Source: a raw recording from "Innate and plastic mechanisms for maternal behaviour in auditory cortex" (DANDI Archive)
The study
Mouse pups away from the nest emit ultrasonic distress calls, and virgin females can learn to retrieve them while co-housed with a mother and litter. The authors imaged excitatory or inhibitory neurons in female auditory cortex during tones, pup calls and tempo-morphed calls, to ask how much call sensitivity is innate and how experience and oxytocin shape it.

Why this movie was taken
It samples inhibitory neurons in a pup-experienced (co-housed) virgin female, C57BL/6, left auditory cortex in vivo. Pup calls with changed intervals between syllables were played; the session name includes j1a, listed as a non-prototypical call. Sound times are not stored, so no brightness change can be tied to a sound. One grey two-photon panel: a calcium indicator (type not recorded) brightens as calcium rises with firing. About 3.9 raw frames per second; 230 frames, 0 to 58.62 s, from raw frames 62-295 of 2020. Each frame is a centred 5-frame running mean (1.3 s) with 1.1 px smoothing, which blurs fast events; fine flicker is photon noise. Contrast is fixed; motion and bleaching are uncorrected. Scale unknown; the view may be rotated or mirrored.

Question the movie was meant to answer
Do inhibitory neurons here change calcium while morphed calls are played, and if so which cells, when, and how similarly?

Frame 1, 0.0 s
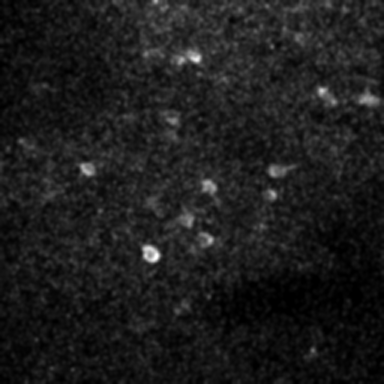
Inhibitory neurons of the auditory cortex are filmed here in an awake-or-anaesthetised state we are not told, in a virgin female who has lived with a mother and pups. GABA-releasing cells are a minority of cortical neurons, which fits the dozen or so scattered somata in this plane; the unlabelled excitatory cells they contact fill the dark tissue between them. In other work, such cells set the gain and timing of excitatory responses, and pup experience shifts the balance of inhibition and excitation so that calls are represented more reliably. Firing opens voltage-gated calcium channels, and the indicator brightens, outlasting the spikes. Calls with altered syllable intervals probe whether these cells care about rhythm.

At the start, the cells differ widely in signal. The brightest soma, below the central group, is a ring around a dimmer centre, as expected when the indicator stays in the cytoplasm and out of the nucleus. Another soma sends out a tapering process, probably a proximal dendrite, and several neurons are barely above the surrounding neuropil. One frame cannot separate high calcium from strong indicator expression or better focus, so this is a baseline: activity must be judged by each cell's change from here. The dark region beside the lower cells is probably a vessel's shadow or poorly labelled tissue.

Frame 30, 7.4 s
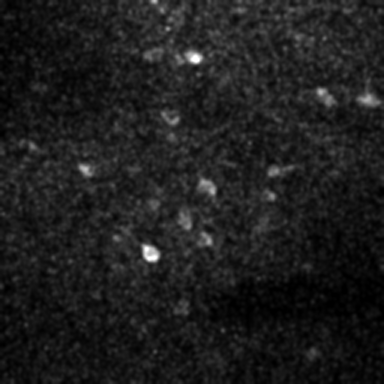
The inhibitory neurons show no strong shared surge of calcium over these seven seconds; the changes are modest and differ from cell to cell. The small soma beneath the process-bearing neuron gives the best candidate for a transient: it brightens by about 2.6-3.6 s, then fades to below its starting level by 7.4 s, a rise and slower fall that would fit a short burst of spikes followed by calcium clearance. The process-bearing neuron and the right member of the upper pair also gain by about 2.3-2.6 s, and the brightest soma climbs from a dip at 1.3 s to 3.6 s, then loses much of that gain by 5.0 s. The neuropil is slightly raised over the same seconds, so a weak common drive is possible. Later the cells diverge: the process-bearing neuron dims while the pair's right member ends brighter.

Several cells also change outline. The brightest soma's dim centre partly fills, a faint upper cell shows a clearer rim, and a soma beyond the dark region nearly doubles near 4.5-5 s and fades. Calcium alone should not redraw cells this way, so brain movement through the focal plane probably contributes. Whether any change followed a call cannot be told.

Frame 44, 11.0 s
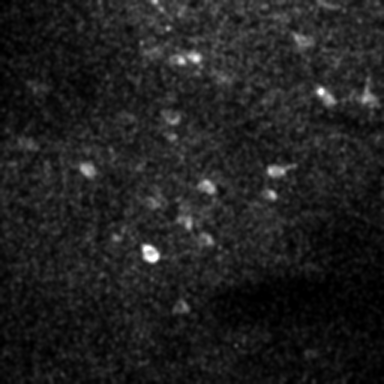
Several inhibitory neurons gain signal in this interval, one after another rather than together, probably as their firing raises calcium. A faint spot beside the brightest neuron, probably a small soma or a slice of one, about doubles near 9 s and sinks again by 10 s, as a brief burst of spikes would produce. The elongated neuron beside the star-shaped cell brightens by about 9.2 to 10.0 s. The process-bearing neuron climbs gradually to about twice its 8.2 s level by 10.5 to 11.0 s, reversing its earlier dimming. The left member of the upper pair rises only near the end, while its immediate neighbour loses about a quarter of its signal. Such staggered timing suits neurons with partly separate inputs, although inhibitory cells of one class often fire together in other work.

Focus is the main rival explanation. A soma nearly invisible before emerges near the top after 9.7 s, the star-shaped neuron exchanges side extensions for an upright process, and the brightest soma regains its dim centre. These outline changes suggest a slow depth shift, so the upper pair's opposite changes are not secure evidence of independent firing.

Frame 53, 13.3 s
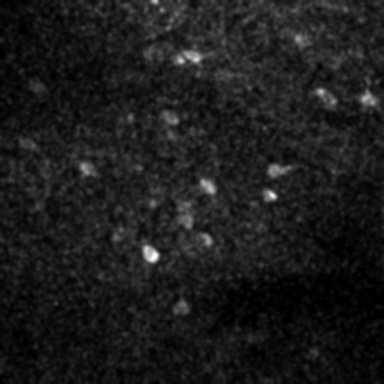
Several inhibitory neurons reach a high point within about a second of each other, a partial shared rise that a common input could produce. The process-bearing neuron, the small soma beneath it and the brightest soma are strongest near 11.8 s, and both members of the upper pair, the cup-shaped upper cell and the central soma peak at about 12.3 to 12.5 s; all then fall by 13.3 s. The neuropil, the mesh of dendrites and axons around them, is also slightly raised at 11.3 to 11.8 s and sinks with them. The small soma stays well above its starting level, and this is its second apparent rise, so repeated bursts of spikes are plausible. The elongated neuron does not join: it declines throughout, as if its firing slowed and calcium was pumped out and buffered.

A change of focal plane competes with firing, especially from about 12.3 s. The star-shaped neuron largely loses its upright process and looks more compact, the elongated cell shows a dim centre, and the brightest soma's centre fills. Neurons do not remodel this fast, so the tissue probably shifted in depth. The rises of the small soma and the process-bearing neuron begin before the clearest outline changes, making them the better calcium candidates, though averaging blurs that order.

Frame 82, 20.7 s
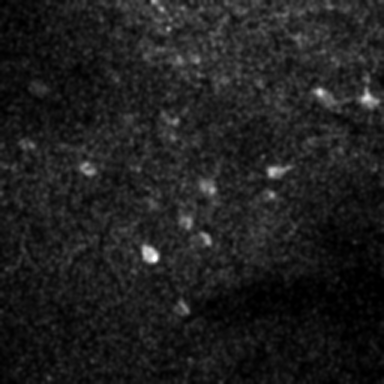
The upper pair of inhibitory neurons fades from strong signal to barely above the neuropil, and a slow shift or tilt in depth explains this at least as well as reduced firing. Both members are bright at 14.6 s, so their dimming at 13.3 s was only a dip. The right member then loses most of its signal between about 15.5 and 17 s, partly recovers near 18 s, and both are faint by 20.7 s. A soma left of the pair and the faint spot beside the brightest neuron sink over the same few seconds, while the star-shaped neuron gains; such a lasting, mixed change across the field would follow if the tissue settled at a new depth. A gradual decline in firing in the pair remains possible.

The small soma beneath the process-bearing neuron also declines, mostly by 16.9 s, ending its second apparent transient. Other cells go the opposite way. One end of the elongated neuron doubles within about half a second near 18.2 to 18.7 s, holds to 19.2 s and then fades, which could be a brief burst, though so quick a jump in averaged frames could also be a single movement. The process-bearing neuron strengthens gradually from about 17 s. Inhibition is thus not withdrawn as a whole.

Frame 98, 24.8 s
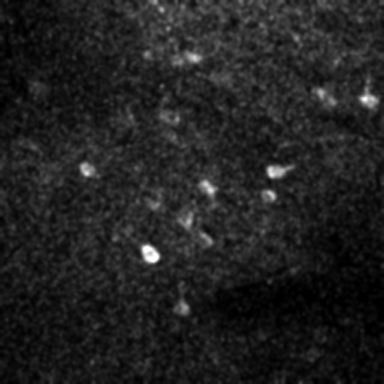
Several inhibitory neurons gain signal again, probably through renewed firing in some and a focal shift in others. The process-bearing neuron is the better calcium candidate: its soma keeps climbing to about 23.3 s and stays bright while keeping much the same tapered form, as sustained or repeated spiking would produce. The small soma beneath it follows, rising from about 23.6 s, but it also becomes a ring around a dim centre, so better focus could explain much of that gain.

The neuropil also brightens briefly, by about 15% near 21.5 s and again from about 24 s. The star-shaped neuron brightens sharply with the first rise, so a weak input shared by some cells and by the surrounding dendrites and axons is possible. The upper pair recovers only partly by 21.5 to 22.0 s, then the right member grows brighter as the left weakens, which suggests partly separate inputs if this is calcium. However, a thin process appears beside the brightest soma from 21.5 to 24.1 s and is lost by 24.8 s, far too fast for growth and retraction, so depth changed as the pair returned.

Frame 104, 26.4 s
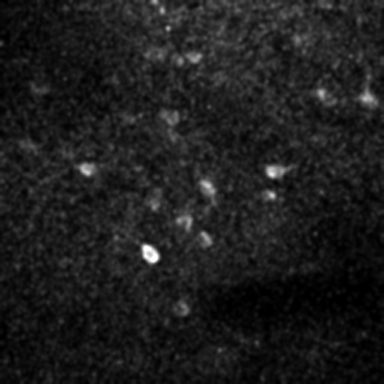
The inhibitory neurons mostly lose signal or change outline here, through a shift in depth and probably the end of a weak shared rise. The neuropil is about 15% above its usual level at 25.1 s and back to normal by 26.1 s; the brightest soma and the soma far to the left are also strong near 25 to 25.6 s and then ease, so part of the fading may be falling calcium across the network. Depth changes too. The lowest neuron loses its upright process and becomes a faint ring by about 25.9 s, while the central soma left of the small soma gains a downward process and the brightest soma shows a short one by 26.4 s. Dendrites cannot appear and vanish within a second, so different slices of these cells are being sampled.

The small soma beneath the process-bearing neuron turns from a ring into a compact spot, which supports the view that focus drove much of its recent gain. The right member of the upper pair dims steadily from about 25.1 s and the star-shaped neuron weakens late; falling calcium is possible in both, but neither is secure. The process-bearing soma stays fairly bright while its process fades, so its calcium may remain raised.

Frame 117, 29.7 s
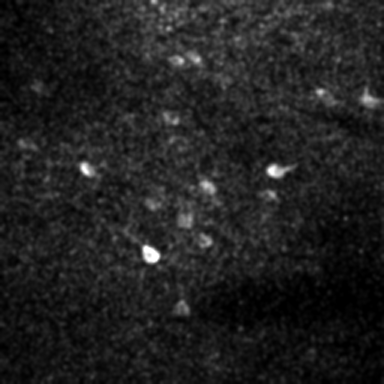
Several inhibitory neurons now dim and recover nearly together, the closest thing yet to a shared change, though it is still partial. The process-bearing neuron, the brightest soma, the soma far to the left and the upper pair all weaken toward about 28.2 s, when the pair almost merges into the neuropil, then strengthen to 29.7 s. The neuropil sinks slightly by 27.6 s and rises about 13% above its usual level by 29.7 s. Renewed firing under a common input could produce the rise, as such input would also load calcium into dendrites and axons, but the small soma stays weak and the central soma to its left gains little.

A sweep of the focal plane away and back would also dim and restore separated cells together. The lowest neuron changes from a ring to a peaked form, the small soma flattens into an arc, and the brightest soma shows a thin process again at the end. The process-bearing neuron keeps its tapered form throughout, so its late rise, by about 60%, is the best calcium candidate, but its dip makes persistently high calcium doubtful.

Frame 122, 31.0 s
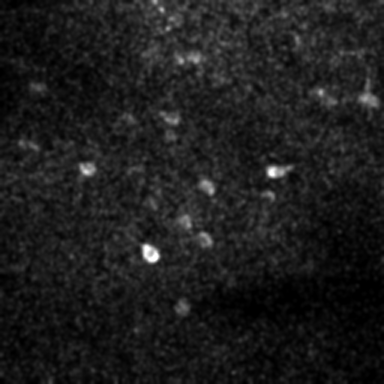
The inhibitory neurons show no new calcium transient here; the recent partial rise ends while the tissue shifts through the focal plane. The soma far to the left dims from about 30.5 s, the process-bearing neuron and the left member of the upper pair dim modestly, and the neuropil falls back to its usual level by 31.0 s. Calcium clearing after shared firing would do this.

Depth is changing as well. The brightest soma's thin process is clearest at 29.9 to 30.2 s and nearly gone by 31.0 s, while its dim centre opens into a clear ring. That pairing fits a slice moving from the dendrite's level to one through the nucleus, where the indicator is excluded. The far-left soma turns from a solid oval into a cup with a darker middle, so its loss need not all mean falling calcium. The star-shaped neuron's upright process lengthens as the lowest neuron goes from peaked to round. A focal sweep can therefore explain part of the dip and recovery around 28.2 to 29.7 s, but neuropil and somata rose and fell together, so common input is not ruled out.

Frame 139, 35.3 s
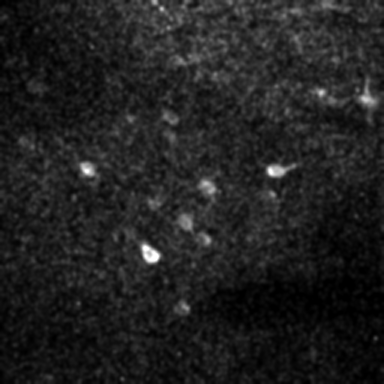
The inhibitory neurons go through another partial dip and recovery, at first more likely from tissue movement than from shared firing. The process-bearing neuron, the soma far to the left and, about a second later, the brightest soma dim by about 30 to 50% between 31 and 33 s. The star-shaped neuron does the opposite at 32.5 s: its soma becomes compact and bright for about a second as its upright process disappears, and by 35.3 s it has processes above and below. Its dendrites cannot have been rebuilt in three seconds, so this slice moved in depth. The neuropil hardly changes during this dip, which also favours movement over a network-wide change.

The upper pair fades from about 33.3 s and stays near neuropil level while the others recover; a local tilt of the tissue could hide both neighbours. A faint soma left of the central group emerges from about 33.3 s and persists. The process-bearing and far-left somata regain their signal by 34.6 to 35.3 s, and in the last half second the neuropil begins to brighten too, by about a tenth. This may be the start of shared activity, but the cells' recovery began earlier.

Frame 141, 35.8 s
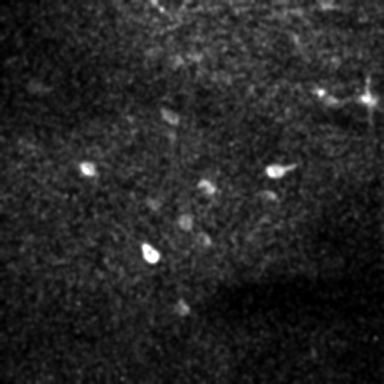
Several inhibitory neurons and the neuropil around them brighten together in this half second, the clearest sign so far of activity shared across the field. The process-bearing neuron and the far-left soma each gain about a fifth, the elongated and star-shaped neurons about two fifths, and the neuropil climbs to about 30% above its usual level. The shadow beside the lower cells does not brighten, so stray light is not the cause. In other cortex, neuropil calcium signals reflect activity in the dendrites and axons of many neurons (PMC5519560), so a common input, from a call, arousal or movement, is plausible. Which of these acted cannot be told.

Depth shifts as well, because the small soma spreads into a thin arc, the central soma to its left becomes a crescent, and the lowest neuron turns peaked. The arc and peak also appeared together at 29.7 s, so the brain is probably returning to a similar depth. A tissue movement could thus add to the gains, particularly in the star-shaped neuron, whose lower process sharpens. The process-bearing neuron brightens with little change in form, which makes it the best calcium candidate.

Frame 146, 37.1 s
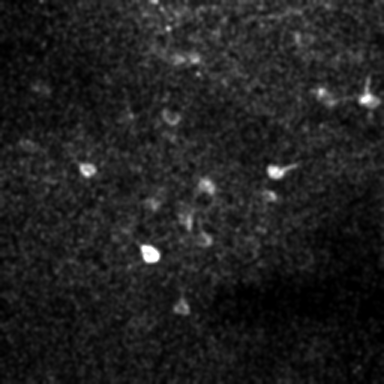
The inhibitory neurons reach the peak of a shared rise and then partly decline. The neuropil is about a third above its usual level at 36.1 s. The process-bearing neuron, the far-left soma, one end of the elongated neuron and the star-shaped neuron all peak near 36.3 s, the first two about 60% above and the others about twice their level at 34.8 s; the brightest soma lags and is strongest at 37.1 s. All but the brightest, and the neuropil, are falling by 37.1 s. A rise over about a second followed by a decline suits a brief volley of spikes driven by common input, with calcium then cleared. The central soma gains little, and the upper pair re-emerges only weakly, so the recruitment is partial.

Depth changes at the same time, so the size of each gain is uncertain. The far-left soma goes from a solid spot to a ring by about 36.6 s, as a slice reaching its indicator-free nucleus would look, the soma just above the brightest cell narrows to a streak, and the lowest neuron becomes a triangular ring with a short upright process. The brightest soma's dim centre fills, partly because its display is saturated. A movement that brought much of the field to a brighter level cannot be excluded.

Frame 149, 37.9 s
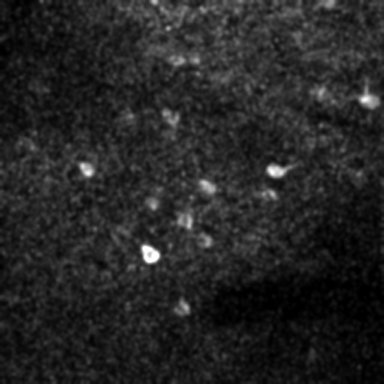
The neuropil brightens a second time, but the inhibitory somata that led the previous rise do not follow it. It climbs from about 37.4 s to 30% above its usual level by 37.9 s, while the brightest, process-bearing, far-left and elongated neurons continue to lose signal and only faint somata, such as the one above the brightest cell, gain. Synaptic input reaching fine dendrites and axons without much somatic firing could do this. A sudden movement of the tissue is at least as likely, because outlines change together.

The last outline changes reverse: the far-left soma closes from a ring to a solid spot while the brightest soma's dim centre reopens. The streak-like soma above the brightest cell widens into two walls around a darker middle, as expected when the slice includes cytoplasm on both sides of a nucleus. The faint upper cup-shaped cell becomes forked, with a trace below it, probably part of a dendrite. The upper pair's right member fades while the left largely holds. The loss of signal in the brighter cells fits calcium clearance after the earlier peak, combined with this return through depth. The faint soma left of the central group becomes more compact, which better focus could explain.

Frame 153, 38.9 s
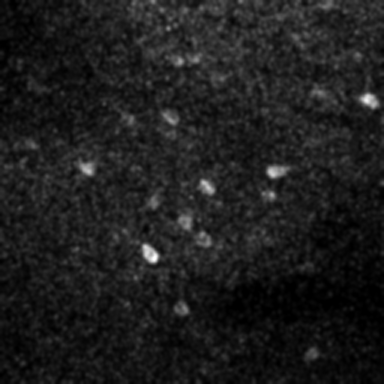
The second brightening of the neuropil ends abruptly, and the inhibitory neurons lose signal with it. The neuropil holds near 30% above its usual level to 38.4 s and is back to that level by 38.9 s. The brightest soma loses about a third of its signal and the process-bearing neuron and far-left soma about a quarter. An end of shared activity could do this, but the fall is steep for a calcium indicator after 1.3 s averaging, so a tissue movement probably contributed, and the dimming does not show that any cell stopped firing.

Other cells show the movement directly. A soma beyond the dark region, only a trace at 37.9 s, grows from about 38.4 s into a round cell body by 38.9 s. Taken alone it could pass for a calcium rise, but other cells change outline at the same time: the lowest neuron turns from peaked to a ring, the star-shaped neuron's upright process almost disappears as its soma becomes compact and bright, and the forked upper cell closes into an oval. The new soma has therefore probably moved into the plane. The brightest soma narrows and the process-bearing neuron loses most of its process.

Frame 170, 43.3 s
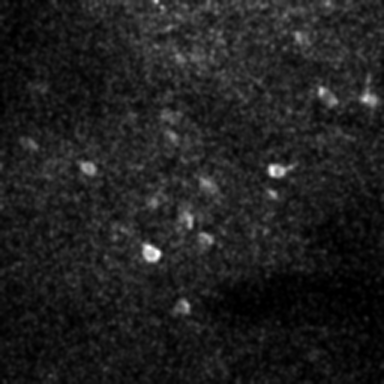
The tissue probably swings back through depth, so most of these inhibitory neurons' gains and losses say little about their firing. The star-shaped neuron is compact and bright until 39.7 s, then dims by 40.4 s as its upright process sharpens. The soma beyond the dark region fades over the same step and is almost gone by 41.0 s, supporting the earlier view that it had moved into the plane rather than fired.

The process-bearing neuron dims further to 39.7 s, then climbs steadily until 43.3 s. Renewed spiking could contribute, but it ends as a ring with a thin, distinct process, so the slice now cuts its nucleus and dendrite more cleanly. The elongated neuron grows from a trace into a full outline after 41.0 s, and the brightest soma broadens into a ring. Meanwhile the upper pair and the central soma left of the small soma fade. These opposite, gradual changes argue against shared firing, though reduced calcium in the fading cells remains possible.

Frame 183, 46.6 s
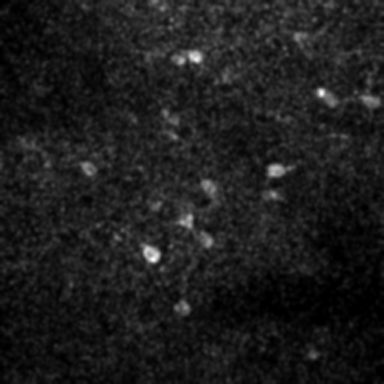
The upper pair of inhibitory neurons returns strongly, probably for the most part because the tissue moves back to a depth that includes them. Both cells barely exceed the neuropil at 43.3 s. The left gains first, by about 44.3 s, then the right overtakes it by 45.6 s and stays brighter to 46.6 s. A rise over one to two seconds that holds would suit sustained spiking, and the unequal gain would suit partly separate inputs. However, the soma left of the pair, the faint spot beside the brightest neuron and the elongated neuron gain over the same seconds, while the star-shaped neuron fades. These are the cells that changed in the opposite directions when the pair was lost near 15 to 17 s, so the earlier slice is probably being restored.

The soma beyond the dark region also re-emerges, from about 45.1 s, and the far-left soma opens into a cup and then a ring. The right member changes from an oblique, uneven shape to a round body, again suggesting better focus. From 46.1 s the star-shaped neuron loses its upright process and the small soma spreads sideways. The process-bearing neuron dims as its ring fills, so reduced firing there is unproven. There is no shared surge.

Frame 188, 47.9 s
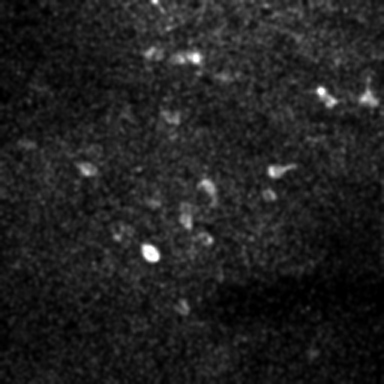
The brightest inhibitory neuron probably raises its calcium here, within a small rise shared by several cells. Its cytoplasmic ring brightens from about 46.8 s and gains about half by 47.9 s while the soma keeps a broadly oval form, as repeated spikes adding calcium faster than it is cleared would produce. Its dim centre nearly disappears, though display saturation may help hide it. Between about 47.4 and 47.9 s both ends of the elongated neuron, the star-shaped soma, the central soma left of the small soma and the soma left of the upper pair all gain too, and the neuropil rises slightly. Common input could do this, but the far-left soma and the small soma hardly take part.

Depth is changing too, so focus may contribute. The star-shaped neuron regains its upright process by 46.8 to 47.1 s, the process-bearing neuron's process lengthens, and the small soma beneath it becomes a compact ring, while the soma beyond the dark region fades. The upper pair's right member stays bright through this shift, which fits either sustained calcium or a cell body deep enough to remain in the slice.

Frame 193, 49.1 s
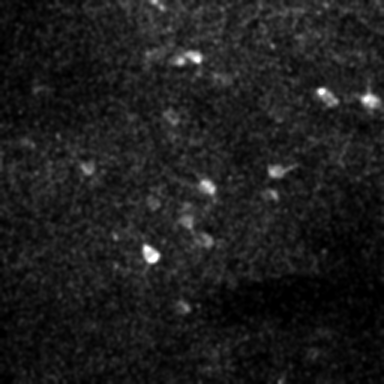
The central inhibitory neuron left of the small soma gives a brief rise and fall, which a burst of spikes or a new slice through the cell could each explain. Its upper cap brightens from about 47.6 s, roughly doubles, peaks near 48.6 to 48.9 s and is already declining by 49.1 s. Meanwhile its curved tail fades and the soma closes from an arc into a compact body with a faint process on its other side, so focus contributes.

The star-shaped neuron peaks at about the same time, and the neuropil is raised by about 10% near 48.1 s, so a weak shared input remains possible. Neighbours are recut over the same second. The star-shaped neuron goes from a triangle to a bright round soma with a thinner upright process, the elongated neuron's two ends merge into an oval, and the far-left soma and the one left of the upper pair dim. The brightest neuron loses about a sixth of its signal as it narrows to a teardrop after 48.4 s, so its recent rise is ending, though the new outline may account for part of this. The upper pair's right member stays bright.

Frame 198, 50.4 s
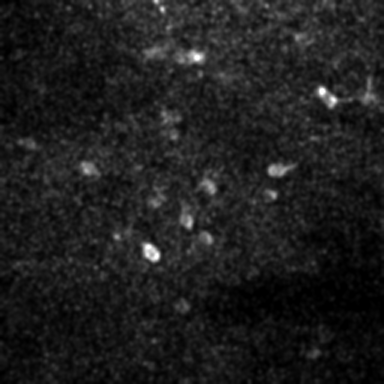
The star-shaped inhibitory neuron probably leaves the focal plane at its soma rather than falling silent. Its bright body loses more than half its signal between about 49.1 and 49.9 s, while its upright process sharpens. Calcium clearance would dim the soma without exposing more dendrite. A thin process between it and the elongated neuron becomes clear by 50.2 s; it could belong to either cell, and does not show that they are synaptically connected.

Other cells are recut too. The brightest neuron's dim centre reopens, the far-left soma broadens, and the lowest neuron fades to a faint ring. The central soma left of the small soma loses its recent gain within about a second, which would suit either calcium clearance after a burst or a return to the earlier slice. The process-bearing neuron brightens modestly from about 49.9 s and keeps its tapered form, making it the better calcium candidate, while the elongated neuron's lower end strengthens as the new process appears. The upper pair's right member stays bright as its partner fades, which could mean separate inputs or a slight tilt. The neuropil is at its usual level, so there is no network-wide change.

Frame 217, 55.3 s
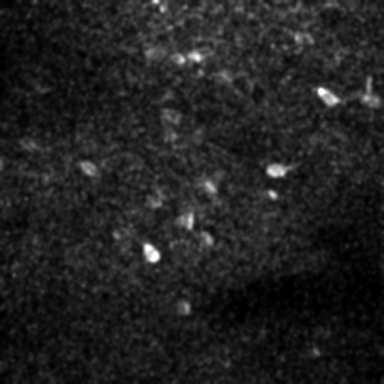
The process-bearing inhibitory neuron probably raises its calcium again, in steps. Its soma brightens sharply by 52.0 to 52.7 s, eases by 53.5 to 53.8 s and is strong again by 55.3 s. Its tapered form persists through most of this, as repeated bursts of spikes would allow, but by the end the soma is rounder and its process thinner, so the last gain may be partly focal. The neuropil rises slightly with both steps, by about 8% near 52 s and 12% at 55.3 s, and the elongated neuron is strong at the same times, so part of the input may be shared.

Depth clearly keeps changing. The thin process between the elongated and star-shaped neurons fades while the star-shaped soma returns by 52.0 to 52.7 s. The elongated neuron dims to about 53.3 s, then recovers with its two ends joined. The small soma passes from an arc to a bright spot only at the end, and the brightest neuron's dim centre closes, reopens and closes again.

The upper pair's right member fades from about 52.7 s and returns at 55.3 s with its partner now distinct, so its signal is not steadily sustained.

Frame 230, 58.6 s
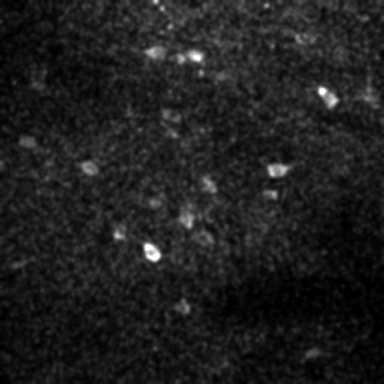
A faint inhibitory neuron next to the brightest one gives a good candidate for a calcium transient. It brightens about threefold from 55.3 to 56.3 s, then fades more slowly by 57.6 s to a level still about twice its start, as a short burst of spikes followed by calcium clearance would do. The same spot flared more weakly near 9 s. The small soma and the upper pair's left member also gain near 55.8 to 56 s, and the neuropil is about 14% above its usual level, so the burst may ride on a weak shared input. The brightest neuron rounds out over the same second, so focus may contribute.

Depth certainly changes later. The brightest neuron becomes a ring with a dim centre by 57.6 s, the small soma beneath the process-bearing neuron flattens from a spot through an arc to a bar, and the star-shaped neuron fades. The soma left of the upper pair strengthens by 58.1 s, while the one beyond the dark region broadens by 58.6 s, so both may have moved into the plane.

Across the movie, the inhibitory neurons show candidate transients at different times and one clear, partial shared rise, at 35.3 to 37 s. Without sound times and motion correction, sensitivity to call rhythm remains untested here.

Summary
Inhibitory neurons release GABA and, in other work, set the gain and timing of excitatory responses in auditory cortex. When they fire, calcium enters and the indicator brightens. Here a dozen or so scattered somata changed mostly at different times, with one clear, partial shared rise. From 35.3 to 37 s the neuropil rose by about a third; the process-bearing and far-left neurons gained about 60%, the elongated and star-shaped neurons about doubled, and the brightest gained about 30%. The neuropil rose again at 37.4-38.7 s, without most of these somata. Weaker partial rises occurred near 12, 21.5, 25, 29.7, 48 and 55.6 s. Candidate rises in single cells came from the small soma (2.6-3.6 and 11.8 s), the process-bearing neuron (climbing to 23 s, and 52-55 s) and a faint neuron beside the brightest one (55.3-56.3 s, then a slower fall).

The tissue also kept shifting in depth. Dendrites appeared and vanished within about a second, and somata alternated between rings and solid bodies. The upper pair's long fade from 15-17 s and return at 44-46 s ran parallel to several other cells and opposite to the star-shaped neuron, so a slow depth change probably explains most of it.

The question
The movie answers this partly. Some inhibitory neurons probably change calcium. Most changes are staggered, but the brightest, process-bearing, far-left and lowest neurons tend to follow the neuropil, whereas the upper pair does not. The best candidates are the shared rise at 35.3-37 s, the faint neuron at 56.3 s and the process-bearing neuron, whose form changed little. None is secure, because outlines change in the same periods, and the second neuropil rise is brief and steep enough to be partly movement. Whether any change followed a morphed call is not answered, since sound times are missing. In another recording of this mouse with interval-morphed calls, stronger field-wide rises return about every 10 s, as repeated sounds might produce; no such regularity is seen here. Brief, weak or fast responses could also be lost in the averaging.

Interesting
1. Neuropil and somata rise together at 35.3-37 s, but largely part at 37.4-38.7 s. In other cell populations, neuropil calcium tracks collective activity (PMC5519560, PMC6338468), so the second rise may be input to dendrites and axons with little somatic firing. Confidence is moderate for the first rise as activity and low for the second. Sound times, a movement record and a calcium-independent marker would test this.

2. A thin process bridges the elongated and star-shaped neurons at 35.8 s and again near 50.2 s. It could bring the two cells into contact, and cortical inhibitory neurons are often electrically coupled in other work (PMC5511827). I am confident that a process exists, but not which cell owns it or that there is a contact. A fine depth stack, then paired recording or electron microscopy, would test this.

3. Cell outlines recur in a steady rhythm in the second half, about every 2.8 s in all ten somata compared, so the brain moves regularly in depth. Breathing or heartbeat, sampled too slowly to be followed directly, could produce this. The rhythm is fairly certain, its cause unknown. Tracking breathing, pulse and movement during imaging would test it.

